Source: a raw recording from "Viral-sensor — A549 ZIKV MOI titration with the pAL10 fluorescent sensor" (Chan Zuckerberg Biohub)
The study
Live A549 human lung adenocarcinoma cells carrying a fluorescent (GFP) Zika-virus sensor were filmed on a Dragonfly confocal, in an uninfected well and in wells given Zika virus at MOI 0.2, 1 or 5 (16 fields per condition, one well each). From general knowledge, not the record, flavivirus sensors of this kind are anchored in the endoplasmic reticulum and move into the nucleus once the viral protease cuts them.

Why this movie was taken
It is one field of the uninfected control, well 03, the reference for the infected wells. Left: sensor fluorescence (white), a projection that may not span the cells' full depth, gamma 0.7, fixed contrast, brightest parts may saturate. Right: label-free phase of the same field, one plane. 100 frames, 30 min apart, 0 to 49.5 h after the first frame; 0.412 µm per pixel, each panel about 211 µm wide. No correction for bleaching, drift or focus. Fields of one well may overlap, so they are not independent replicates. It was not chosen for what it shows.

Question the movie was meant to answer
Without added virus, how do the sensor's brightness and location, and the cells' number, shape and behaviour, compare over time with the infected wells?

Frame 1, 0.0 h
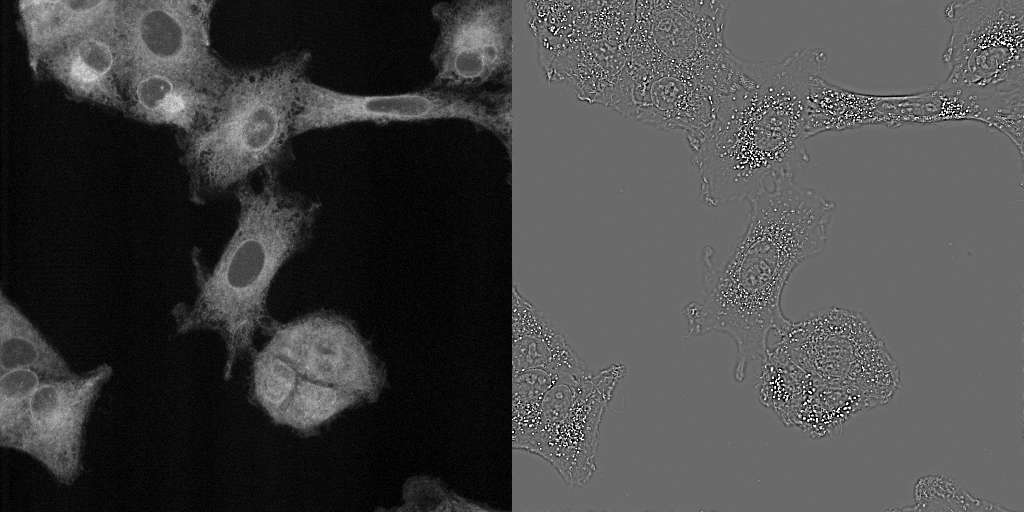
These A549 lung epithelial cells are making a GFP sensor that, if it works like other flavivirus sensors, is held in the endoplasmic reticulum (ER). There, the Zika protease NS2B-NS3, itself working at the ER membrane, could cut it and free the GFP part to enter the nucleus. With no virus added, this well tests how faithfully the sensor stays put while the cells grow, crawl and divide for two days.

The sensor looks uncut at the start. It fills a lacy network reaching into the thin cell margins and rims several nuclei, as expected because the nuclear envelope is continuous with the ER, while most nuclear interiors are darker. They are not as dark as the empty ground, probably from ER above and below the nucleus, though a little free GFP could contribute. In the compact three-cell island the nuclei hardly stand out, more likely because the cells are taller and ER overlies them than because of cleavage. Two cells in the upper group concentrate sensor beside the nucleus, perhaps in densely packed ER or Golgi.

The cells are sparse and well attached. Some sit in islands and others are stretched, with ruffled edges and thin tails suggesting migration. Phase-dense granules, probably lipid droplets, lysosomes or lamellar bodies, gather around nuclei. No cell is clearly rounded for mitosis or dying.

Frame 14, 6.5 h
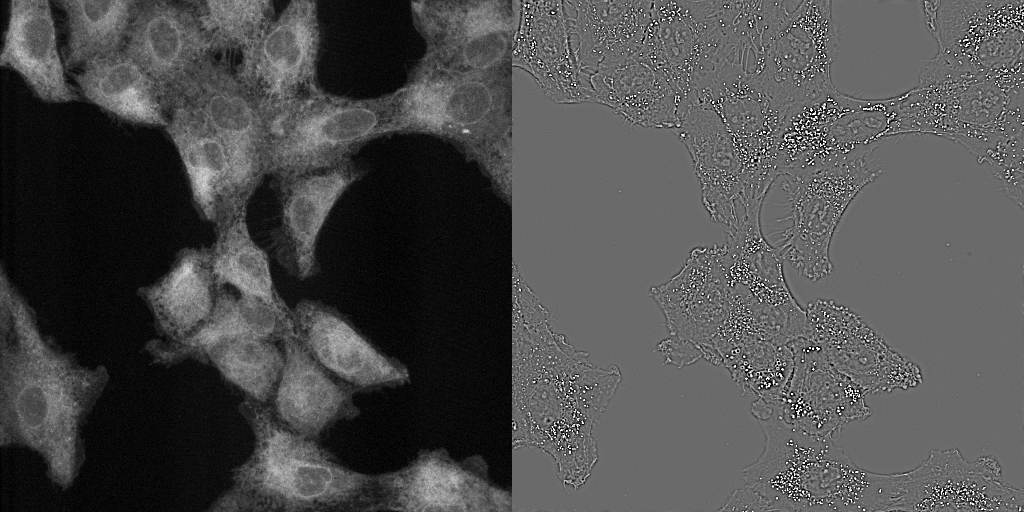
The uninfected cells are cycling and crawling, and their sensor passes through mitosis without obvious nuclear accumulation. Four divide within 2.5 h. A spread upper-group cell shows a dark, sensor-excluding centre at 0.5 h, probably condensed chromosomes, contracts at 1.0 h leaving retraction fibres, and has given two cells with rimmed nuclei by 1.5–2.0 h. One island cell rounds up by 1.0 h and is two by 1.5 h. The spread cell above the island draws in at 2.0 h while an upper-group neighbour rounds around a dark centre; each is two cells by 2.5 h.

The daughters quickly flatten and migrate. With cells arriving from the edges, they join the upper group and island into a loose chain by 6.5 h, while some left-hand cells move out of view.

Sensor again rims the daughters' nuclei, as expected once ER rebuilds the envelope. Several nuclear interiors look less dark than at 0 h. In the spread cell before it divided, nuclear signal rises from about half to about two-thirds of the surrounding cytoplasm by 0.5–1.0 h, then falls back to just over half at 1.5 h. Overlying ER in a thicker cell or a focus change probably explains this, though a little free GFP remains possible.

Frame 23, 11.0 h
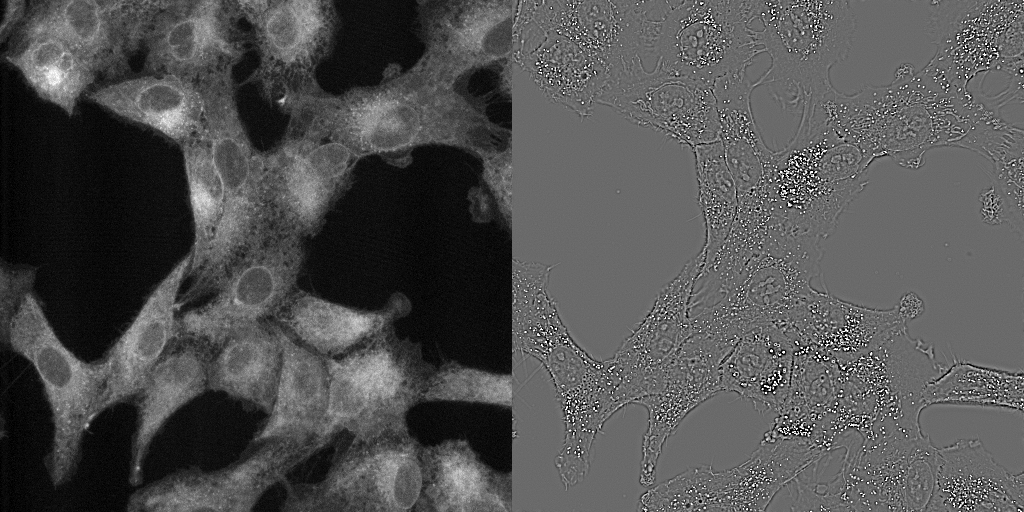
The uninfected cells are migrating and flattening, turning the loose chain into a continuous network, while divisions continue at the margins. The upper-left marginal cell enters mitosis: at 7.0 h it has drawn in around a dark, sensor-excluding patch, at 7.5 h it is a small refractile ball on retraction fibres, and by 9.0–9.5 h two spread cells lie there, probably its daughters. Fresh retraction fibres also appear at the top edge at 7.0 h and the lower right at 8.5–9.0 h, so cells there probably rounded too, but their daughters are not resolved.

The lone cell below the upper group draws in its lower tail, moves into the gap by 8.0 h and spreads as a bridge to the island. The island loosens as its right-hand cell draws out a long tail and crawls outward, and a left-hand cell stretches to reach the spread cell beyond it by 11.0 h. This is probably protrusion at the front with slower release of adhesions behind.

As the bridging cell spreads, sensor falls over its nucleus and cytoplasm together while the nuclear rim sharpens. That fits a thinning cell with less ER above and below the nucleus, but does not exclude a little free GFP. No cell clearly dies.

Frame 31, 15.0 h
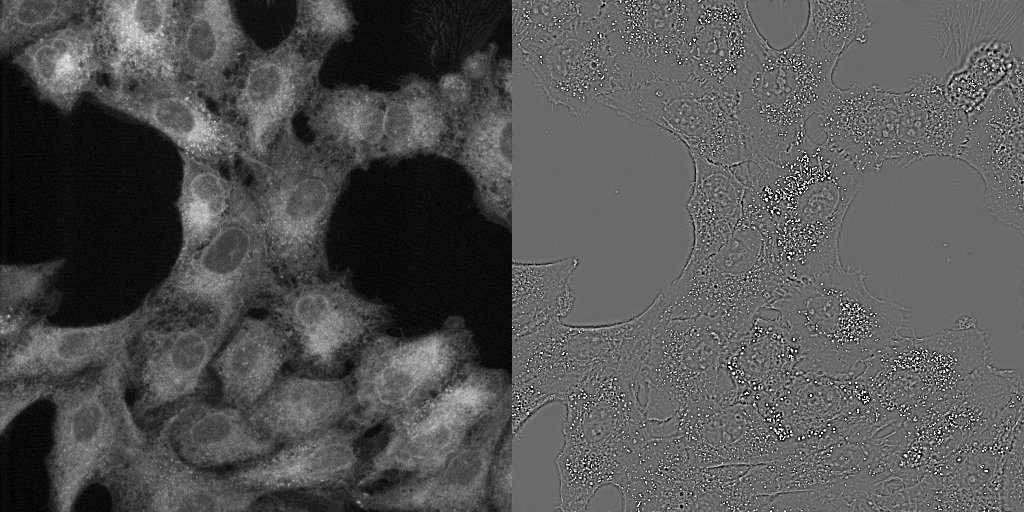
The uninfected cells keep dividing while their spreading margins fill the lower gaps. At the upper right, a spread cell with a clear nucleus at 12.5 h has drawn in by 13.0 h, its sensor patchy and retraction fibres marking its old footprint. By 13.5 h two small cells occupy the site, and by 15.0 h they lie flattened side by side. Sensor outlines their nuclei without an obvious nuclear excess, so this mitosis adds no clear false positive.

The former island pulls apart by 12.5 h, leaving thin tethers across the gap. These are probably stretched cell contacts or retraction fibres. The upper cell then extends a sensor-rich process back and neighbours spread inward, nearly closing the gap by 15.0 h. Actin-driven protrusion probably outpaced contraction.

At 15.0 h another upper-right cell, still spread at 14.5 h, has contracted into a refractile, two-lobed body in which the sensor forms two separate rounded masses, with a fan of retraction fibres left outside. That is most likely a cell just completing division; the rough outline fits the blebbing common as cells exit mitosis.

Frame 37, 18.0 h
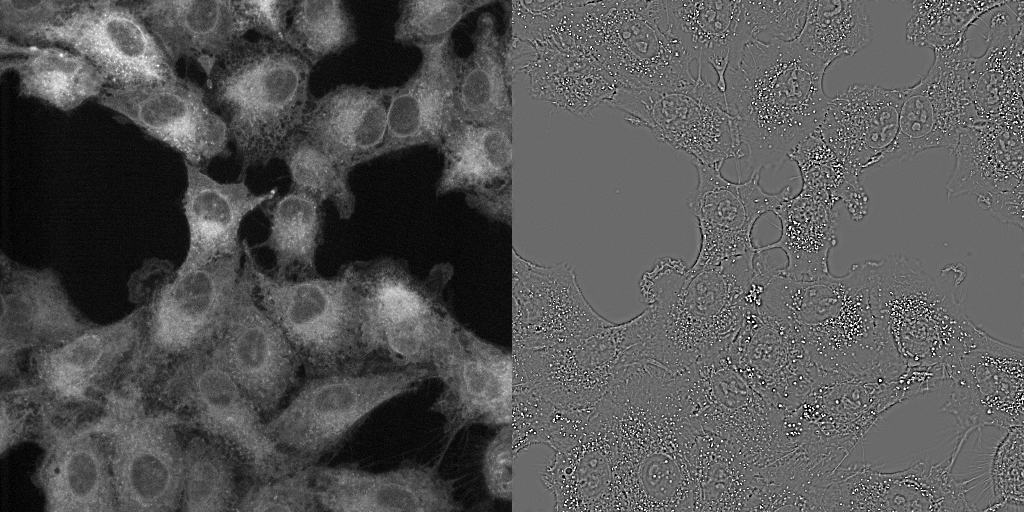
The uninfected cells keep dividing, and one division briefly thins their network. The granule-rich cell on the right of the central bridge stays spread until 16.5 h. By 17.0 h its smooth nuclear rim has given way to patchy, coarse sensor, probably ER reorganising as the nuclear envelope breaks down. By 17.5 h it is two refractile rounded bodies, with retraction fibres over the vacated ground, and by 18.0 h two small daughters are reattaching. Sensor rims the lower daughter's nucleus; the upper one is hazy, but neither shows a clear nuclear excess.

The lobed upper-right cell from 15.0 h has separated into two cells by 15.5 h, and the lower one has a rimmed, darker nucleus by 17.0 h, confirming division. Just below, a cell at the right margin contracts from 16.0 to 16.5 h, leaving retraction fibres, and respreading cells re-cover that ground by 17.5 h; another division is possible but is partly out of view.

At the lower right, neighbours pull apart from about 16.0 h. Thin tethers span the widening gap, then largely give way by 18.0 h, probably because migration and contraction outpull their contacts. Meanwhile, small ruffles push into other open ground.

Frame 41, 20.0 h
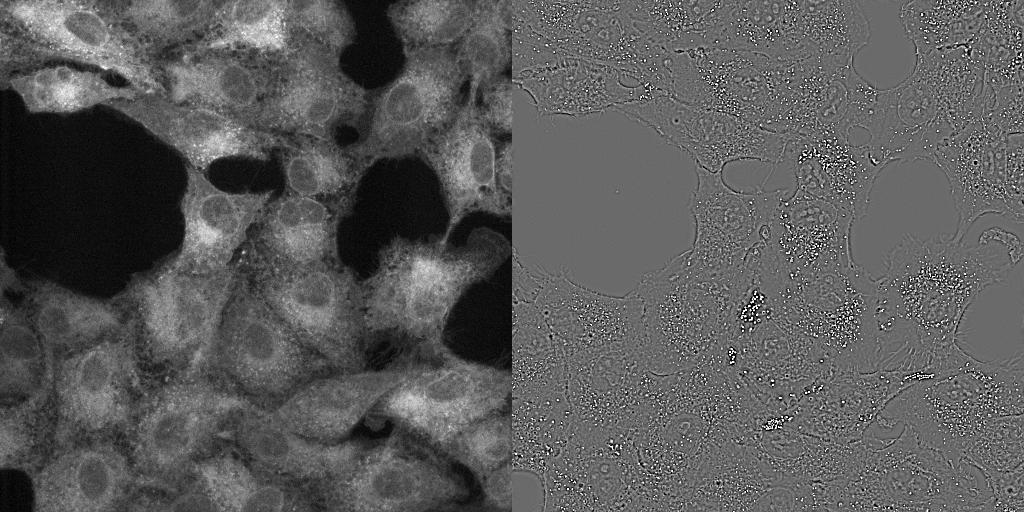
The uninfected cells are closing the gaps by extending protrusions and re-forming contacts as recent daughters spread. At the lower right, a cell pushes a ruffled, ER-containing lamella into the gap from 18.5 h and reaches the tapered cell opposite by 20.0 h. The granule-rich cell above also ruffles outward, then redirects a broad lamella to the right and meets its upper neighbour's tail, splitting the large right-hand opening. Actin-driven protrusion probably leads, with the ER following.

The central daughters flatten and seal the small space beside them. The upper daughter's nucleus, hazy at 18.0 h, is now sharply rimmed and darker inside, which argues against lasting nuclear sensor. The lower daughter shows two adjoining nuclear outlines from about 19.0 h, more likely a lobed nucleus than two, though binucleation remains possible.

At the lower-right edge, another cell divides. It is drawn in at 18.0 h, its sensor coarse and retraction fibres crossing the ground it left, and by 18.5 h it is two blebbing, refractile bodies, one below the other. By 19.5–20.0 h both have smoothed and are spreading, so the blebbing belonged to mitotic exit, not death.

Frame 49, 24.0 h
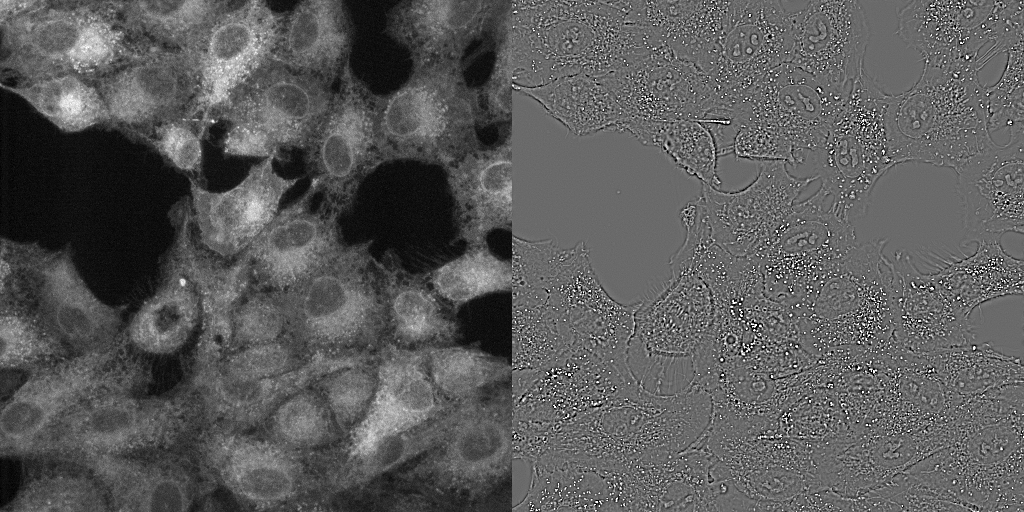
The uninfected cells divide in a cluster, so the network keeps opening gaps and refilling them. Four cells complete division. One at the lower right is rounded at 21.5 h and double by 22.0 h, and the central cell above it goes from patchy sensor at 22.0 h to two daughters by 23.5 h. The cell bordering the oval gap and the granule-rich right-hand cell are each two compact bodies at 23.5 h, respreading by 24.0 h. The granule-rich cell leaves retraction fibres over its vacated ground, which probably guide its daughters' respreading. A fifth cell, beside the large left-hand opening, has just rounded at 24.0 h. Its sensor-rich membrane surrounds a dark ring, probably prometaphase chromosomes excluding ER.

The lower-right daughters' nuclei remain pale two hours after division. Thick or overlapping cytoplasm is likely, though a little free GFP is possible.

The earlier two-lobed nucleus now has one oval, creased outline, favouring a lobed nucleus over binucleation.

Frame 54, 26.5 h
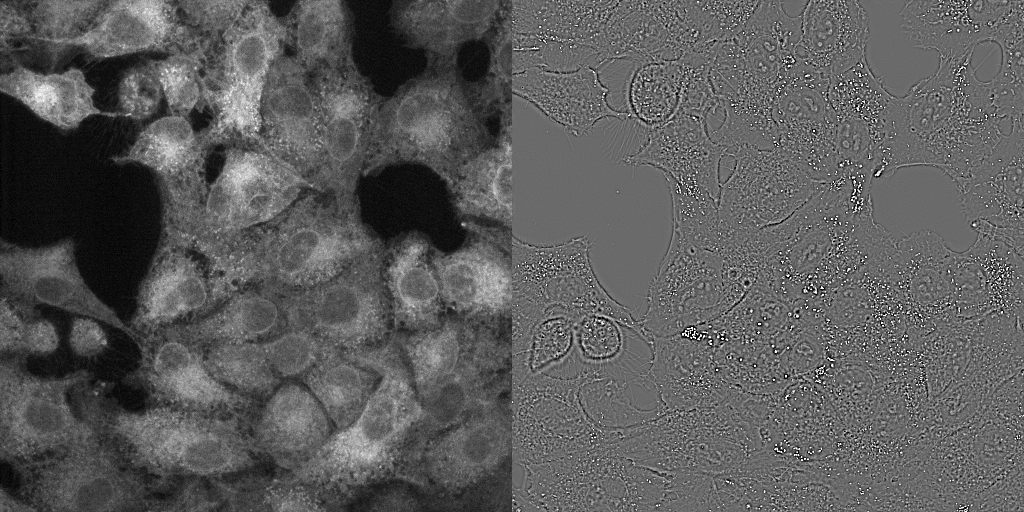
The uninfected cells keep cycling, and their daughters and neighbours re-cover vacated ground within hours. The cell that had just rounded beside the large left-hand opening has divided by 24.5 h. Sensor rims both daughters' nuclei at 25.0 h, as expected once ER re-encloses the chromosomes. The upper daughter's nucleus then looks multilobed at 25.5–26.0 h and less so at 26.5 h, probably uneven envelope reassembly that rounds out as the nucleus expands, though micronuclei are possible.

Above it, a lamella climbs the edge of the opening and meets the upper cells by 25.5 h, while the oval gap narrows to a slit.

At the lower left, a cell contracts around a dark, sensor-excluding centre at 26.0 h and is two refractile bodies at 26.5 h. An upper-left cell, spread with a distinct nucleus at 26.0 h, is now rounded and mottled, trailing retraction fibres. Mitotic entry is likely, but daughters must confirm it. No new daughter shows clear nuclear excess.

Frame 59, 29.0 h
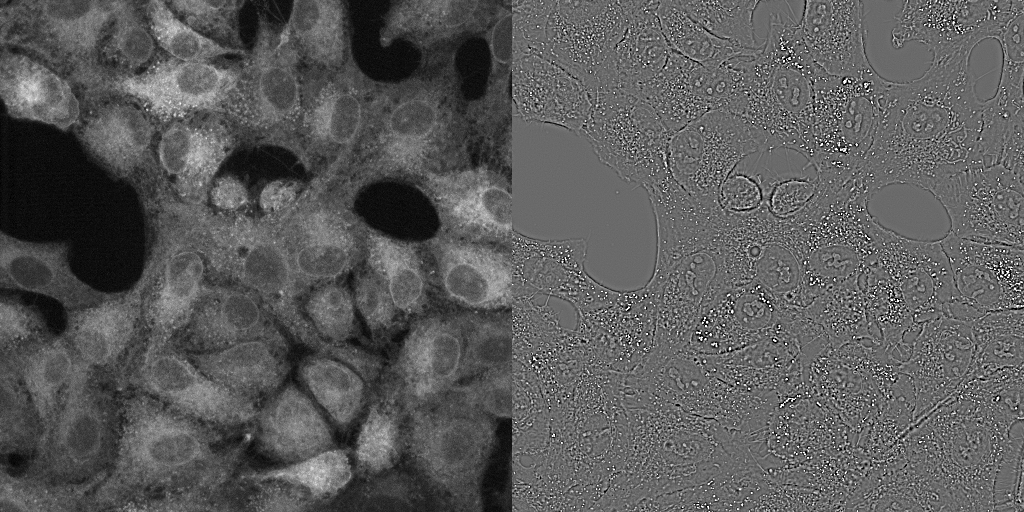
The uninfected cells are still dividing often while their neighbours hold the network together. The upper-left cell's mitosis is now confirmed. Two smaller cells replace it at 27.0 h and move apart, the lower one spreading along the large opening. The two lower-left bodies flatten within about an hour, supporting division there too.

Three more cells divide. In the cell beside the former oval gap, the creased nuclear outline becomes irregular at 27.5 h and the centre excludes sensor at 28.0 h, probably as the envelope breaks down around condensed chromosomes. It retracts sharply between 28.0 and 28.5 h, leaving fibres, and is two bodies by 29.0 h. The bright lower cell shows dark patches at 28.0 h and two daughters at 28.5 h; a cell right of centre rounds at 28.5 h and is double by 29.0 h.

The upper-left pair's upper daughter has a dark, rimmed nucleus, while the lower one's stays hazy, probably from overlying ER. The right-hand opening shrinks to a smooth oval, probably by crawling, perhaps with edge tension.

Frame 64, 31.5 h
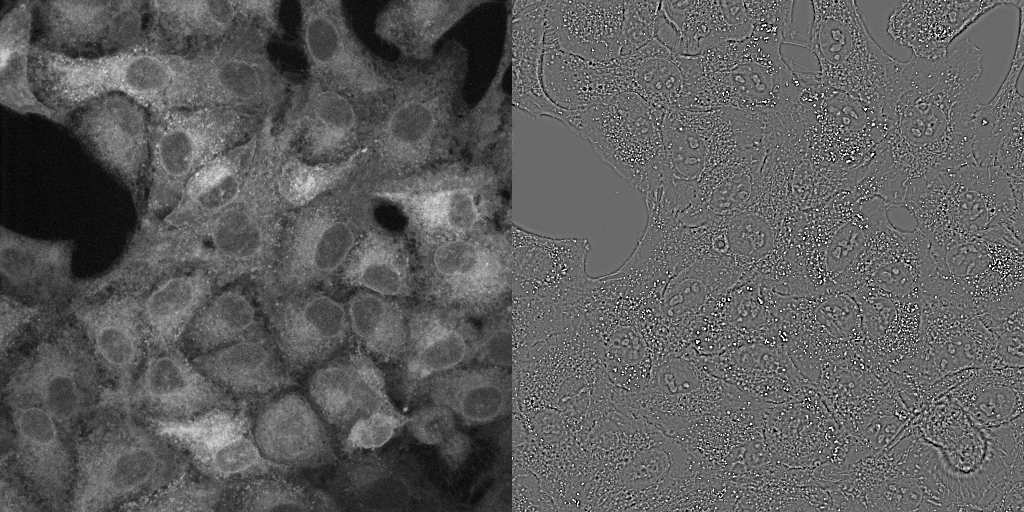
The uninfected cells are rebuilding the network after the last divisions, and most gaps bordered by spreading cells are closing. The pair beside the former oval gap re-covers its vacated ground by 30.0 h, and the right-hand daughter draws out a long tail. The other oval opening shrinks steadily to a small hole, and a left-hand gap seals, probably by crawling. Near the upper edge, cells pull apart instead, stretching a thin tether at 30.5–31.0 h.

The right-of-centre daughters, compact and hazy at 29.0 h, have rimmed nuclei with darker interiors by 31.5 h, favouring overlying ER over retained free sensor. The left daughter beside the former oval gap has sensor across only part of its nuclear outline. ER folded over the nucleus fits better than soluble GFP, which should spread more evenly. A compact lower cell remains pale, so slight release is not excluded.

Between 31.0 and 31.5 h, a spread lower-right cell contracts into a refractile, lobed body. Late mitosis is likely, but death remains possible until daughters appear.

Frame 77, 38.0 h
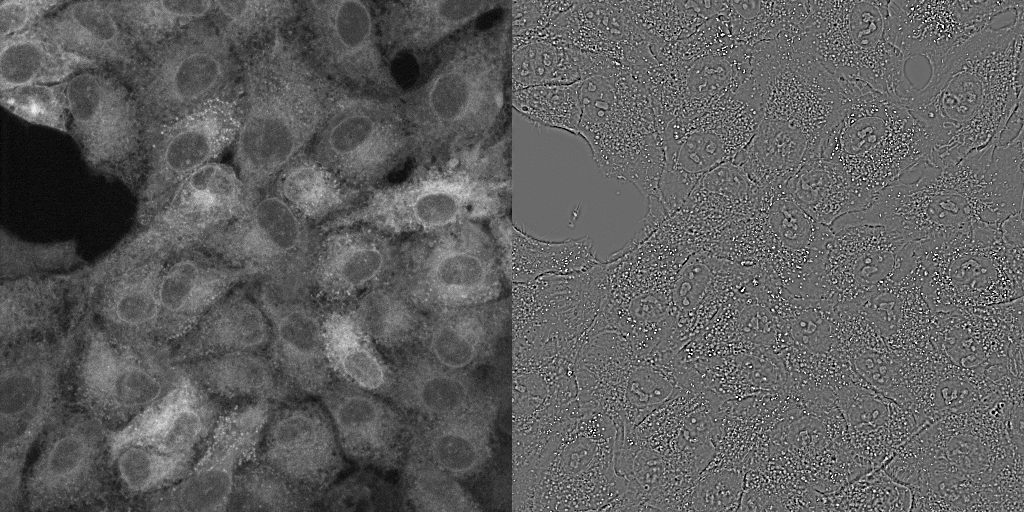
The uninfected cells now form a nearly continuous sheet, spending this stretch mainly crawling and spreading, with few divisions. The lower-right cell that had become lobed is two small rounded cells by 32.0 h and these then flatten, confirming mitosis over death. Beside it, a sensor-rich cell stretches into a rod, its nucleus trailing, then shortens with a rimmed oval nucleus by 35.0 h, probably after squeezing between or over neighbours.

Spreading cells seal the right-hand hole by 33.5 h and reduce the upper-right openings to small holes; the large left-hand opening persists. Along its upper edge, a cell that lies flat at 34.0 h draws in at 34.5 h, its sensor coarse around dark patches. At 35.0 h only a refractile ball remains in view, and by 36.0 h it has respread with a rimmed nucleus. This is probably another mitosis, with the second daughter beyond the margin.

Most nuclei stay rimmed and darker inside, even beside cytoplasm rich in sensor, with no clear nuclear accumulation. Bright puncta near some nuclei may be lysosomes or dense ER.

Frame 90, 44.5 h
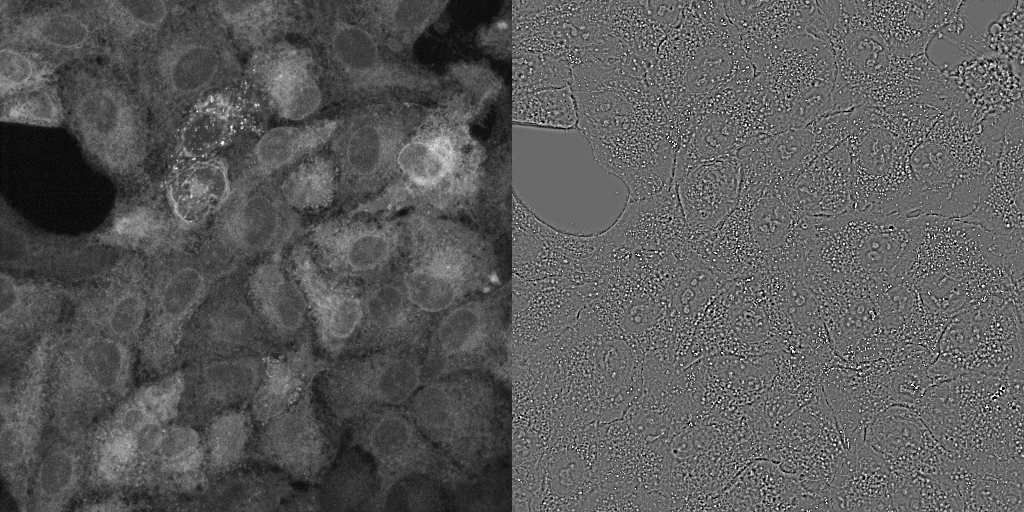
The uninfected cells are still dividing in the near-complete sheet while ER sensor reorganises sharply in a few of them. An upper-central cell draws in by 39.0 h, its sensor patchy around a dark centre and retraction fibres crossing the vacated ground; two daughters lie there by 39.5 h. A puncta-bearing lower cell, its nucleus rimmed at 41.5 h, excludes sensor from a dark centre at 42.0 h. From 42.5 h two compact cells occupy its place, one with puncta and a rimmed nucleus by 43.0 h, so puncta alone do not stop division. At the upper right, a spread cell shows a dark centre at 44.0 h and two granular bodies over a reopened gap at 44.5 h, almost certainly dividing.

Left of the upper-central daughters, the granular cell's sensor gathers into ever brighter puncta from about 40.5 h, around a still-dark nucleus. Lysosomal or autophagic uptake of ER is plausible, as is ER fragmentation under stress; viral cleavage should brighten the nucleus instead. Its lower neighbour has coarse, curved sensor membranes by 44.0 h, perhaps early mitosis or stress.

The formerly stretched right-hand cell compacts, and the patch over part of its nucleus joins the adjacent sensor-rich mass, favouring overlying ER. The left-hand opening narrows.

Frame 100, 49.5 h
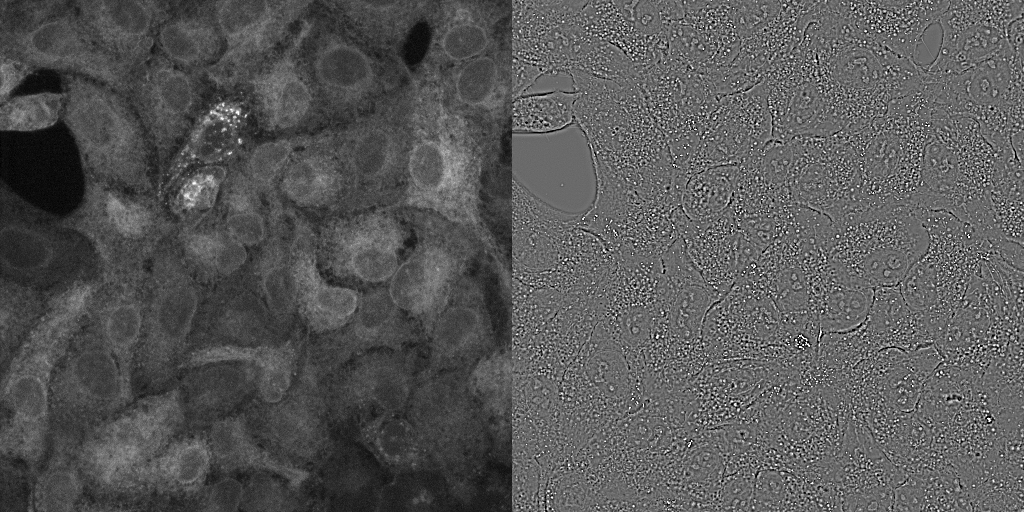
The uninfected cells end the movie still dividing in a nearly closed sheet, with most sensor still in ER and around nuclei. The upper-right bodies are two neighbouring cells with rimmed, darker nuclei by 46.0 h, confirming division. At the lower edge, a cell rounded at 45.0 h is two by 45.5 h. Beside the sensor-rich pair, a spread cell contracts around a dark centre at 46.0 h, and two small rimmed nuclei lie there by 48.0 h. Above the pair, another draws in around a dark centre at 48.0 h, leaving retraction fibres; two rimmed nuclei by 49.0 h and a sealed gap by 49.5 h support division.

The pair's lower cell condenses its curved membranes into a coarse, bright mass by 45.5 h and stays compact without dividing. That makes the early mitosis suggested at 44.5 h unlikely and favours ER stress, aggregation or autophagy. Its neighbour's puncta brighten further until about 47.5 h. A few lie over its mostly dark nucleus, as discrete spots unlike the even signal expected of released soluble GFP.

The right-hand bright cell respreads and loses its nuclear patch, again favouring overlying ER. A few nuclei remain pale, so slight background release stays possible.

